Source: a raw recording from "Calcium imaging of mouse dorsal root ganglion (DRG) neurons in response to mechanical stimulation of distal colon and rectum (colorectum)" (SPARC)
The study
The authors record sensory neurons in ganglia still connected to the distal colon and rectum (colorectum) ex vivo, applying distension, mucosal shear and chemicals to the colorectum, to characterise the neurons' sensitivity and locations.

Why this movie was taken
It is one of many recordings covering ganglia, mice and stimuli, not chosen for what it shows. L6 DRG, female mouse, 14.8 weeks, saline group. VGLUT2 neurons express GCaMP6f (brighter when calcium rises); few of a ganglion's neurons serve the colon. The stimulus, read from the file name, is fluid flow along the colorectal lining; onset times are not recorded. "lyr1" is probably a focal layer (unsure). Top: widefield fluorescence, reduced in size. Bottom: same field, aligned, showing each spot's rise over its baseline relative to its surroundings (black none, white 4%), lightly smoothed in space and time. It hides changes shared by the whole field; focus shifts, movement or debris can light it up, and rings or crescents during shifts are probably dust. The 174 frames are one in 12 of 2077, so brief events can be missed. No time stamps or scale; complete recordings in this series last about 30 to 35 s.

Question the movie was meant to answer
Do any neurons in this ganglion change calcium during mucosal shear, and if so, which and when?

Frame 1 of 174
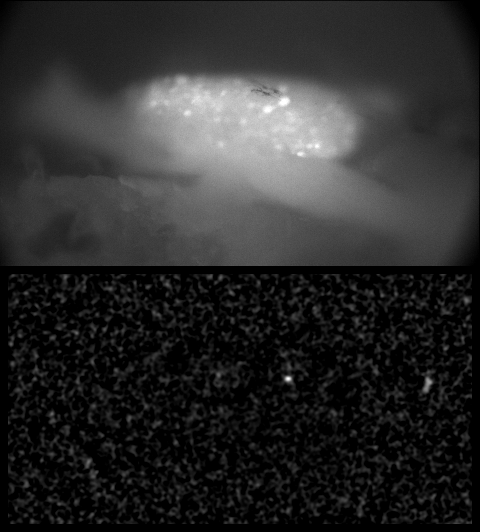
This is an L6 dorsal root ganglion, a cluster of sensory cell bodies still wired to the colorectum. Each neuron's axon splits, with one branch running to the periphery and the other to the spinal cord. In colon afferents, force on the lining would open mechanically gated channels in the endings. Spikes then travel toward the cord and can also invade the soma, where voltage-gated calcium channels open and GCaMP6f brightens. The soma therefore reports activity that began centimetres away. Flow along the mucosa tests which neurons sense shear; since few L6 cells serve the colon, a sparse response or none is expected.

At present the ganglion is mostly quiet. Many VGLUT2 somata are visible, a few very bright, with the pale nerve or root trunks leaving on either side, but standing brightness reflects reporter level, resting calcium and depth as much as firing. One compact, soma-sized spot inside the ganglion, close beside the brightest pair, is already above its baseline. It is probably a neuron with raised calcium, either spontaneously active or still recovering from earlier spikes; with flow onset unknown, it cannot yet be called a shear response. A second, elongated patch lies beyond the ganglion's edge, where no somata are seen, so drifting material or tissue movement is likelier than a neuron.

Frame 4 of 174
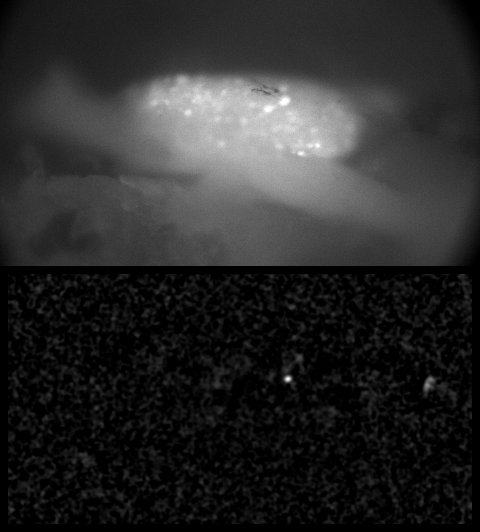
The same single neuron holds its calcium above baseline while the rest of the ganglion stays quiet. Its signal beside the brightest pair keeps its soma-sized outline and position with no clear decay, which favours a cell over drifting material. If the recording is of the usual length, only about 0.6 s has passed. In DRG somata, calcium and GCaMP6f often take longer than that to fall after a burst, so a plateau this short fits either continued firing or slow clearance by pumps and mitochondria. No onset has been seen, so a link to shear remains open.

A much fainter patch persists from the second frame nearer the ganglion's upper margin, but it is too weak and diffuse to count as a second active neuron. The patch outside the ganglion changes from a streak to a curved shape, unlike a fixed soma, strengthening the case for movement or debris. The darker background probably reflects the smoothing settling in, not neurons falling silent.

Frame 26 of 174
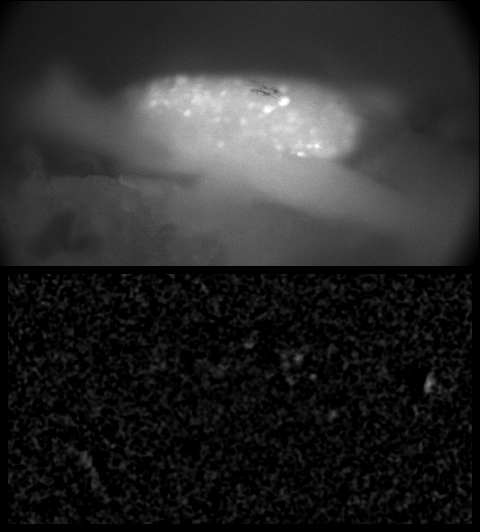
A second neuron begins to take up calcium while the first one clears it. The soma just beyond the brightest pair leaves a flat baseline about 3.6 s in, if the recording has its usual length, gains 2 to 3% within the next 0.7 s and is still raised, a little weaker, at the end. Spikes arriving from the periphery would open its calcium channels at this pace, and the rise comes while neighbouring somata stay flat, so a local shift is not needed to explain it. It is the first onset in the movie and could mark the start of flow, but the flow time is not recorded.

The starting neuron beside the pair falls from about 4% to about 1% over roughly 4 s, with a partial recovery midway. That suits pumps, ER and mitochondria clearing calcium after earlier spikes, with a few more spikes in between. The ganglion wavers by only about a tenth of a soma width, which could account for 1 to 2% at this spot, not 4%. Faint neighbours that strengthen as it dims may be partly motion.

The patch outside the ganglion persists where no somata are seen.

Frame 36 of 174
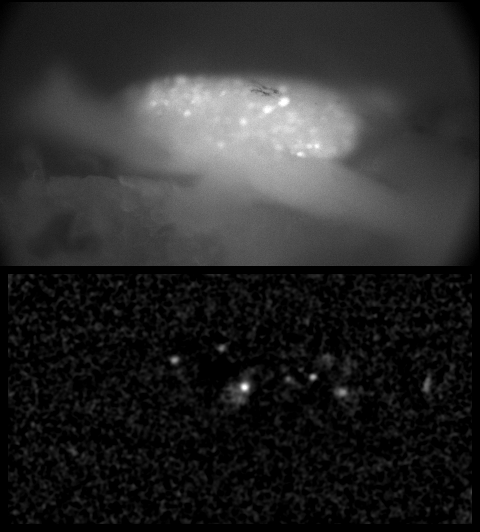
The ganglion recruits several neurons over about 2 s, if the recording has its usual length. The soma just beyond the brightest pair climbs to about 4%, the far-end soma and one at the upper margin, away from the pair, build from near baseline to about 3%, and a second upper-margin soma joins last. Each brightens smoothly in one place without a dark partner, as it would if spikes added calcium faster than the cell removed it. The ganglion moves by about a tenth of a soma width, which would change these somata by less than 1%.

These places also brighten when the same ganglion is recorded during colorectal distension, so the cells are probably colon afferents. Shear is a reasonable trigger here, though the flow time is unknown.

The central soma gives the strongest signal but a poor one: it brightens and dims within fractions of a second, together with a diffuse patch beside it and opposite to the tissue on its other side. One neuron's calcium cannot darken its neighbours, so a local tissue shift or a change in the light path explains it better.

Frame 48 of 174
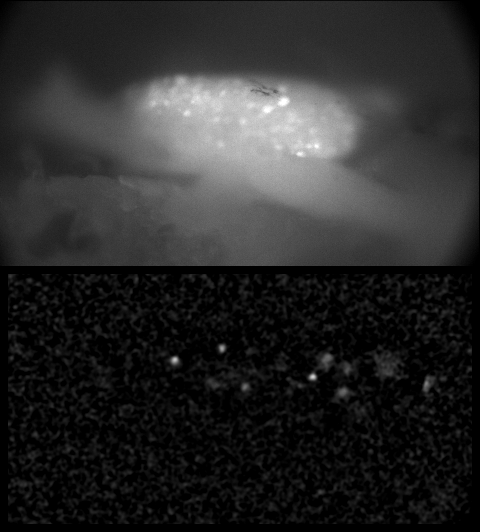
Four neurons hold raised calcium while the central soma flickers. Over about 2 s, if the recording has its usual length, the two somata at the upper margin strengthen to about 4% or slightly more, the soma just beyond the brightest pair stays near 4%, and the broader far-end soma peaks above 3% and then weakens. Sustained elevation at fixed, soma-sized sites fits repeated spikes reaching the cell bodies faster than pumps and mitochondria clear calcium. Different time courses in neighbouring cells argue against one shift in depth holding all of them up. The neuron that was bright at the start brightens again briefly and fades.

The central soma dims, brightens and dims again within fractions of a second, each time opposite to the tissue on one side of it. Small tissue motion, perhaps from flow or gut contraction, explains this better than firing. A diffuse patch also grows beyond the ganglion's end, where no somata are resolved, so motion or drifting material is still contributing. No cell can be assigned to shear from timing alone.

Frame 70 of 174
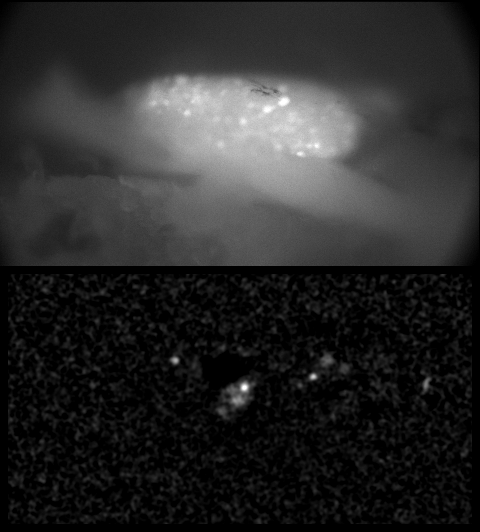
Two neurons keep a steady calcium plateau for roughly 4 s (assuming the usual recording length): the upper-margin soma farthest from the brightest pair stays at 3.5 to 4%, and the soma just beyond the pair at about 4%. A level this flat suggests continued firing, with calcium entry matching clearance. The second upper-margin soma loses its signal within about 0.7 s, so it seems to fire more briefly, and the far-end soma declines slowly from about 2% to below 1%, as clearance outpaces entry.

A further neuron, between the pair and the steady one, gives a short rise and fall: it reaches nearly 4% and fades again in about 2 s, as a brief burst of spikes would.

The central soma pulses throughout, roughly every 0.7 s, rather than building up. The patch beside it rises with each pulse as the adjacent tissue falls below baseline. That paired change points to a rhythmic local shift or a change in the light path, perhaps passed on from flow or the gut. No flow response can be assigned from timing alone.

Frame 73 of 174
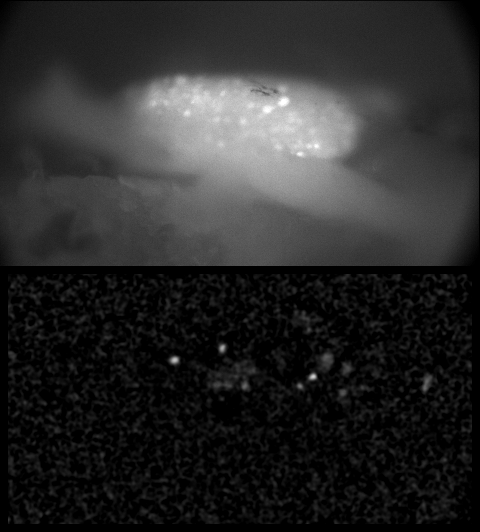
The disturbance around the central soma reverses, while the neurons beyond it carry on. Within about half a second (assuming the usual recording length), the central signal collapses together with the broad area around it. The neighbouring region that had been below baseline becomes faintly raised, while part of the formerly raised area drops below. Calcium clearance in one soma would not reverse a neighbouring region, so this signal is mostly mechanical or optical.

The two steady somata, at the upper margin and just beyond the brightest pair, keep 3.5 to 4.5% through the reversal, which supports sustained calcium from repeated spikes. The second upper-margin soma returns, climbing to about 4% over the same half second at the place where it was raised before. The rise is several times larger than the small displacement here could give and leaves no dark partner, so a fresh burst is likelier than motion. The far-end soma also starts to rise again. Nothing here ties any cell to shear.

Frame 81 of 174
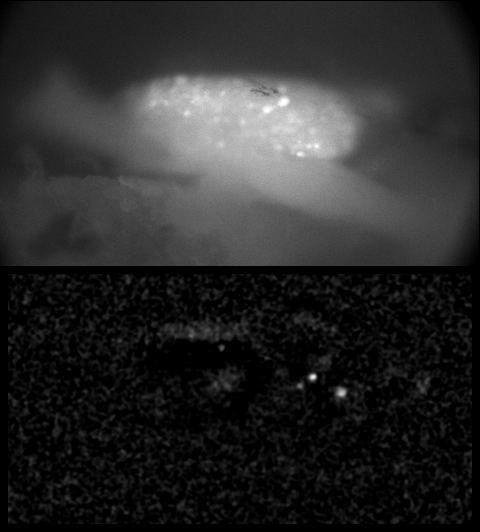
The far-end neuron, raised earlier and then faded, climbs again and becomes one of the clearest calcium signals. Its soma climbs to about 4% over roughly a second (assuming the usual recording length) and holds there in place, as it would if a new burst of spikes opened its calcium channels and entry then kept pace with clearance. The soma just beyond the brightest pair stays raised near 4.5 to 5%.

The upper-margin soma farthest from the pair does the reverse, losing most of its signal in about 0.4 s and the rest within a second. A pause in firing could do this: in L6 DRG, GCaMP6f signals separate spikes arriving at up to 4 per second [PMC6513768], although calcium transients in some DRG neurons last seconds [PMC6709205]. The second upper-margin soma weakens only partly, so the margin did not simply go out of focus.

Later, light grows just outside the upper border while a broad strip inside it falls below baseline, indicating drifting material or a shift. The loss had already happened, so that strip did not cause it. Shear remains unproven as the trigger.

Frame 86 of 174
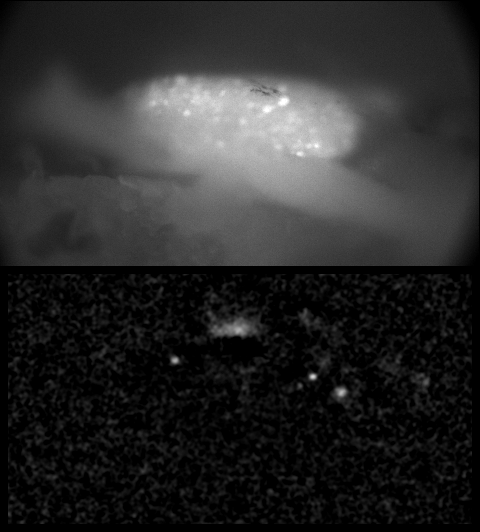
The upper-margin neuron away from the brightest pair becomes active again. Its soma reappears at exactly its earlier place and strengthens from near baseline to more than 3% over about 0.6 s (assuming the usual recording length), as spike-driven calcium entry would produce. The below-baseline strip is withdrawing from this position at the same moment, so uncovering may help. But the cell had dimmed about a second before that strip arrived, so its earlier loss was probably a true fall and this a true return, a pause between two bouts of firing. The second upper-margin soma meanwhile fades inside the strip, where calcium and masking cannot be separated.

The two neurons beyond the brightest pair stay raised for about another second, the nearer slightly weaker. Their persistence while the disturbance changes elsewhere strengthens the calcium reading, probably continued firing or slow clearance. The light outside the upper border contracts and brightens toward the middle as the central patch fades, which suggests drifting material or local tissue movement, not neuronal recruitment. Shear remains unproven as the trigger.

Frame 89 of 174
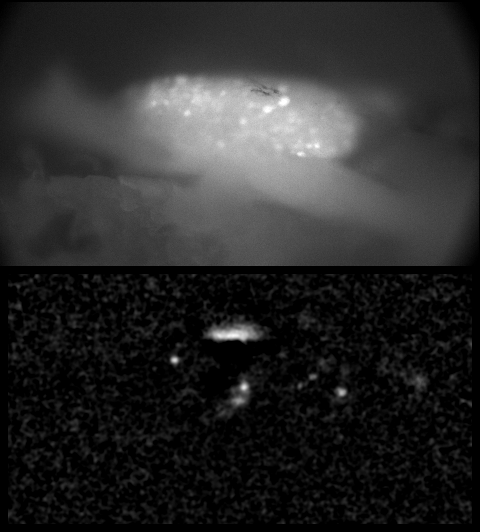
The neuron just beyond the brightest pair loses more than half its signal within about 0.4 s (assuming the usual recording length), while its neighbours hold. A fall this quick could mean a pause in firing, since GCaMP6f in L6 DRG somata can follow separate spikes [PMC6513768], or a small change in visibility; the pace alone does not decide. The far-end neuron and a faint spot beside the pair do not fall with it, which makes a shift of that whole region less likely.

Light along the upper border brightens and sharpens while the tissue inside it falls further below baseline, as expected if that edge moves or material drifts over it. The central soma re-emerges with a curved, diffuse tail within about half a second. Spikes could raise its calcium, but this repeats its earlier behaviour, rising as the tissue beside it darkens, so a mechanical or optical cause remains likelier.

The far-end neuron and the upper-margin one at the opposite end stay near 4%, the latter even as the dark region deepens nearby. That supports raised calcium in both, though neither can be tied to shear.

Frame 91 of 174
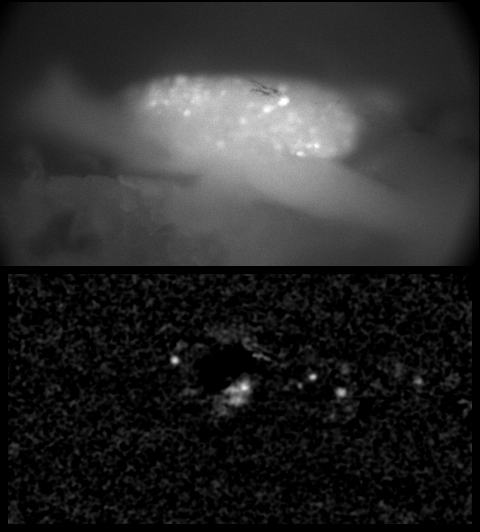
The ganglion is still disturbed, and this now has an independent marker: the dark, non-fluorescent strands near the brightest pair leave a thin bright trace in the rise map, as a small displacement would. Over about 0.4 s (assuming the usual recording length), the light along the upper border collapses and the below-baseline area spreads inward. The central soma loses its sharp peak and merges into the patch beside it, which again suggests shift or defocus rather than calcium clearance.

The neuron just beyond the brightest pair climbs back from about 2 to 4% in the same place. A fresh burst of spikes raises GCaMP6f this quickly, and the faint spot close beside it does not change with it. The motion around the strands is close enough that altered visibility cannot be excluded.

The far-end soma and the one at the opposite end barely change through this disturbance. They remain good candidates for sustained calcium, through continued firing or slow clearance, with no demonstrated link to shear.

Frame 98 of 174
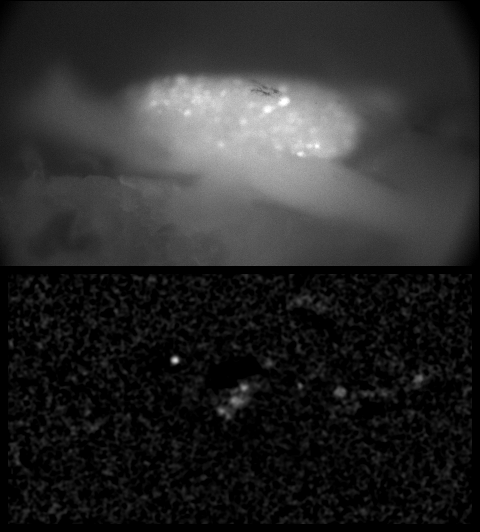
Two neurons now show the gradual decline that calcium clearance would give. Over about 1.3 s (assuming the usual recording length), the far-end soma dims in place from near 4 to below 2%, and the soma just beyond the brightest pair falls from about 4 to 1%. Both are paced as pumps and mitochondria might clear calcium once spike-driven entry slackens. The far-end outline also softens, so slight defocus could contribute there.

The central soma sharpens and peaks for about half a second, then falls quickly along with the patch beside it, while the tissue on its other side is darkest and then recovers. Spikes could produce the rise, but this mirrored pattern fits tissue shift or a change in the light path better. Motion probably continues: the trace along the dark strands disappears, and a paired bright-dark arc forms outside the ganglion, where there are no somata.

The soma at the opposite end stays compact and nearly steady above 4%, consistent with continued firing. No candidate can be tied to shear from timing alone.

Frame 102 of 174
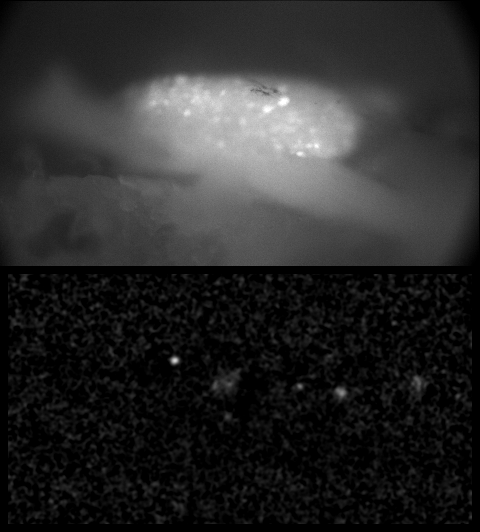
The far-end neuron's decline reverses: over about 0.8 s (assuming the usual recording length), its soma brightens modestly and regains a compact outline. A few new spikes could add calcium faster than the cell removes it. But the soma sharpens just as motion signs change around it, so a return toward focus could contribute. A small spot just beyond the brightest pair is weak but persistent. It lies more than a soma's width from the neuron that has just faded there and was already faintly raised earlier, so it is a separate site, not that neuron returning.

The central soma loses its signal with the patch around it within about 0.4 s. Light then gathers in the area that had been below baseline, while tissue on the side toward the brightest pair darkens. That swap points to tissue shift, not neuronal recruitment. The paired arc outside the ganglion also fades.

The soma at the opposite end stays compact at about 4%, consistent with sustained calcium. No response can yet be tied to shear.

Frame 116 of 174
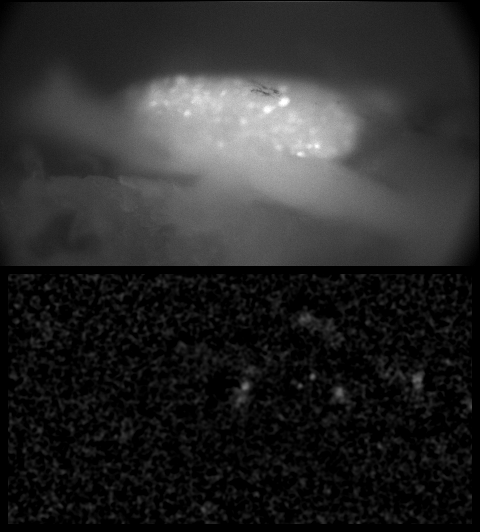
The upper-margin neuron at the end away from the brightest pair stops signalling. It holds near 4% until about 1 s into this interval (assuming the usual recording length), then falls to about 1% within roughly 0.8 s. The tissue around it drops below baseline and light streaks along the dark cleft beneath the nerve trunk, where there are no somata, so the ganglion or its nerve is moving. But the cell starts to fade before this and stays dim after the dark area recedes, so firing has probably ended and calcium been cleared, with motion adding to the loss.

The far-end neuron persists, slightly dimmer and softer. The neuron just beyond the brightest pair, dark for about a second, returns in its earlier place to about 3% and begins to weaken, beside the separate weak spot that persists. A brief burst would do this, though it arises during the shift. The central light also moves toward the pair and condenses, which calcium inside a fixed soma cannot do. Timing alone does not link these changes to shear.

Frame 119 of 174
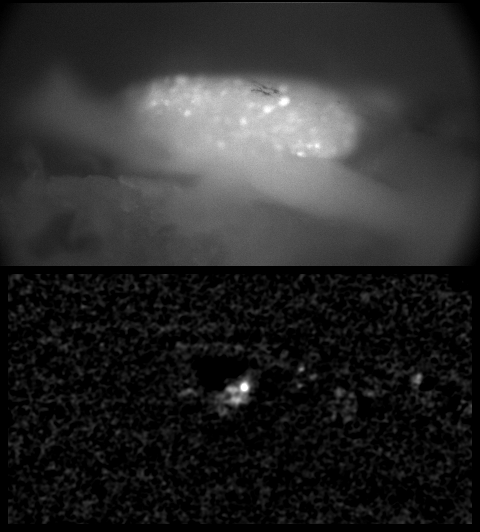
A neuron between the brightest pair and the previously steady soma becomes active. It climbs from about 1 to 3% within roughly 0.6 s (assuming the usual recording length), at the place where a brief rise was seen before, while the weak spot and the steady soma's site close to it stay almost level. A spike burst admitting calcium into this one cell would do that. The ganglion is moving at the same time, so the early part alone is not conclusive.

The central soma's signal, as strong as any so far, comes with that motion. The soma brightens steadily and stands out more in the fluorescence image, as calcium entry would also make it do. But a diffuse patch beside it rises at the same time, while the tissue on the side away from the brightest pair drops sharply below baseline. One neuron's calcium cannot explain that pairing, so refocusing or displacement probably supplies much of the rise.

The far-end neuron looks fainter and more spread out because light rises around it; the soma itself stays near 1.5%. No shear response can be identified from this interval alone.

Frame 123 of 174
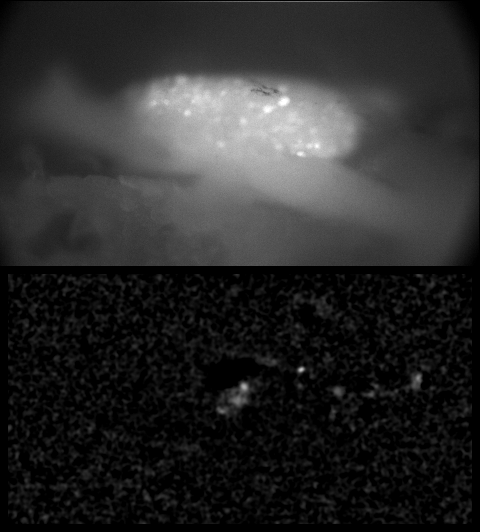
The newly active neuron just beyond the brightest pair keeps gaining calcium as the disturbance beside it collapses. Its soma climbs from about 3 to 4.5% over 0.7 s (assuming the usual recording length) in one fixed place, while the previously steady soma next to it fades to about 1%. Spikes adding calcium in one neuron alone would give this; a slight tilt could sort closely packed cells in the same way, but would not favour so large a rise.

The central soma stays bright for roughly 0.5 s, then loses much of its signal within about 0.2 s, together with the patch beside it and as the darkened tissue next to it recovers. The shared, mirrored timing, more than the speed, says that refocusing, displacement or a change in the light path supplied most of its peak. The remaining below-baseline tissue extends toward the brightest pair, showing that the ganglion is still disturbed.

The far-end neuron condenses back to a weak, compact spot near 1.5%, consistent with a little calcium still to clear. Neither cell shows a response attributable to shear from timing alone.

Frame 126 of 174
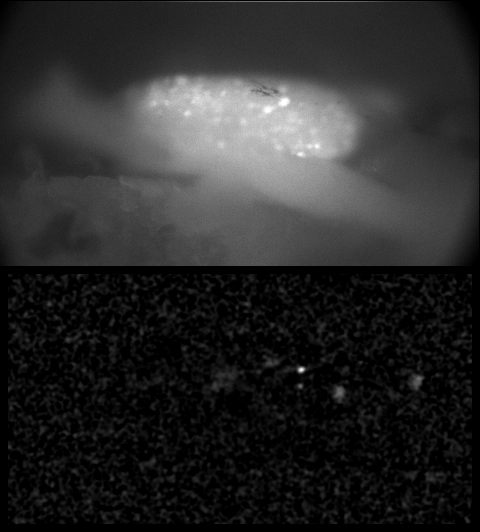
The newly active neuron near the brightest pair reaches a strong calcium rise as the ganglion swings back from its last shift. This soma, nearer the pair than the one that was steady earlier, reaches about 5% over roughly 0.6 s (assuming the usual recording length) and stays compact through the reversal, consistent with continued spikes. A weak neighbour stays faintly raised, and a thin line now crosses the main spot, so small movement may still contribute, but far less than the rise itself.

The central soma and its patch disappear while the neighbouring below-baseline area recovers and then turns faintly bright. Opposite changes ending together fit reversed displacement or refocusing rather than calcium.

The far-end neuron is slightly stronger and broader over the same interval, below 2%. A little firing could do this, but refocusing as the tissue settles fits equally well. The patch outside the ganglion persists where no somata are seen, showing that a lasting signal alone does not prove calcium. No shear response is established.

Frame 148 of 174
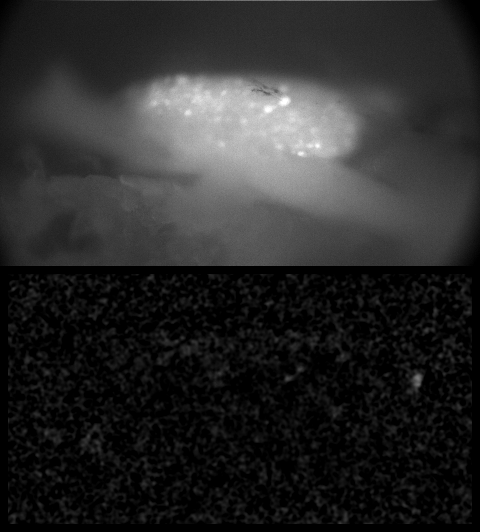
The ganglion's active neurons return toward baseline. The neuron near the brightest pair stays at 5% at first, then falls unevenly to about 1% over some 3 to 4 s (assuming the usual recording length), at a pace that suits pumps, ER and mitochondria clearing spike-driven calcium. The weak spot below it fades too, as a different spot, at the place of the neuron that was raised when the recording began, appears faintly beside it; these are separate sites, not one that moves.

The far-end neuron holds for over a second, then loses its remaining signal within about 0.7 s. Around the same time the ganglion shifts back by about a tenth of a soma width, to where it lay in the opening seconds, and the diffuse central patch gives way to a narrower one, then fades. The displacement is too small to erase the far-end soma, so its firing may simply have stopped as the tissue relaxed, perhaps when a stimulus ended.

The patch outside the ganglion persists. Apart from that faint returning cell, no neuron is recruited.

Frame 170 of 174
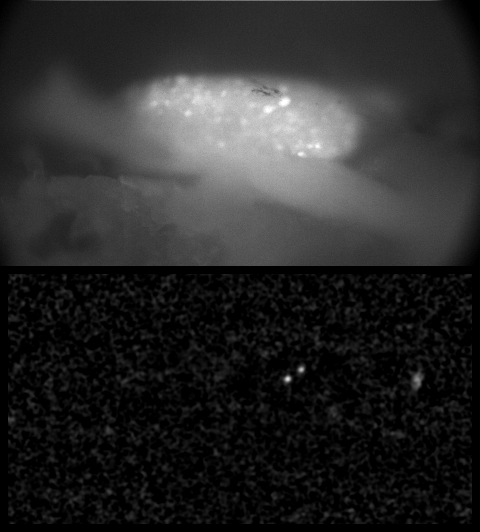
Two neurons beside the brightest pair fire on while the rest of the ganglion is quiet. The one farther from the ganglion's centre rises to about 3.5% within 1.2 s (assuming the usual recording length), then falls and recovers twice, about 1 s apart, like repeated short bursts. The nearer one stays at 1 to 2% and climbs to nearly 4% only at the end. Their separate timing suggests two cells, each driven by its own spikes.

Motion is an unlikely cause here. The ganglion is at its stillest, and nothing nearby falls below baseline. Neither site lies on the brightest pair, whose somata stay flat, and the fluorescence image and rise map line up. The nearer site is where the neuron raised at the very start sits, and the other is where the late burst appeared, so both cells have been active before.

This activity continues after the plateau neurons have gone quiet, so it looks spontaneous rather than evoked. The patch outside the ganglion persists, and no flow response can be added from this interval.

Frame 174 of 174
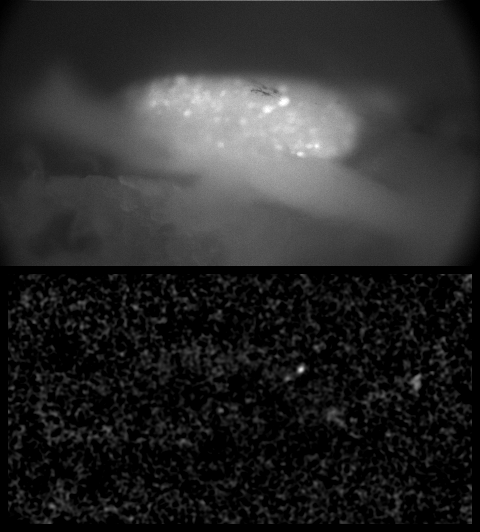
One of the two late neurons loses its signal as the recording ends, while its partner stays raised. Over about 0.7 s (assuming the usual recording length), the site nearer the ganglion's centre dims from nearly 4 to below 2%, but the other stays compact near 5%. Separate calcium levels in two neurons fit this. A small shift in the last frames could account for part of the fall, because the dimming cell lies close to a very bright one. A diffuse patch grows lower in the ganglion, too broad for one soma. The general speckle is probably the smoothing running out of frames.

Across the movie, four neurons gave rises far larger than the motion could produce, with plateaus or repeated rises, starting between about 4 and 7 s and gone by about 25 s: two at the upper margin, one just beyond the brightest pair and one at the far end. They are probable shear responders, and the missing flow time is what keeps this from being proof. The last two neurons look spontaneous. Most L6 neurons probably do not serve the stimulated lining, though weak or brief responses could be hidden by movement or sparse sampling.

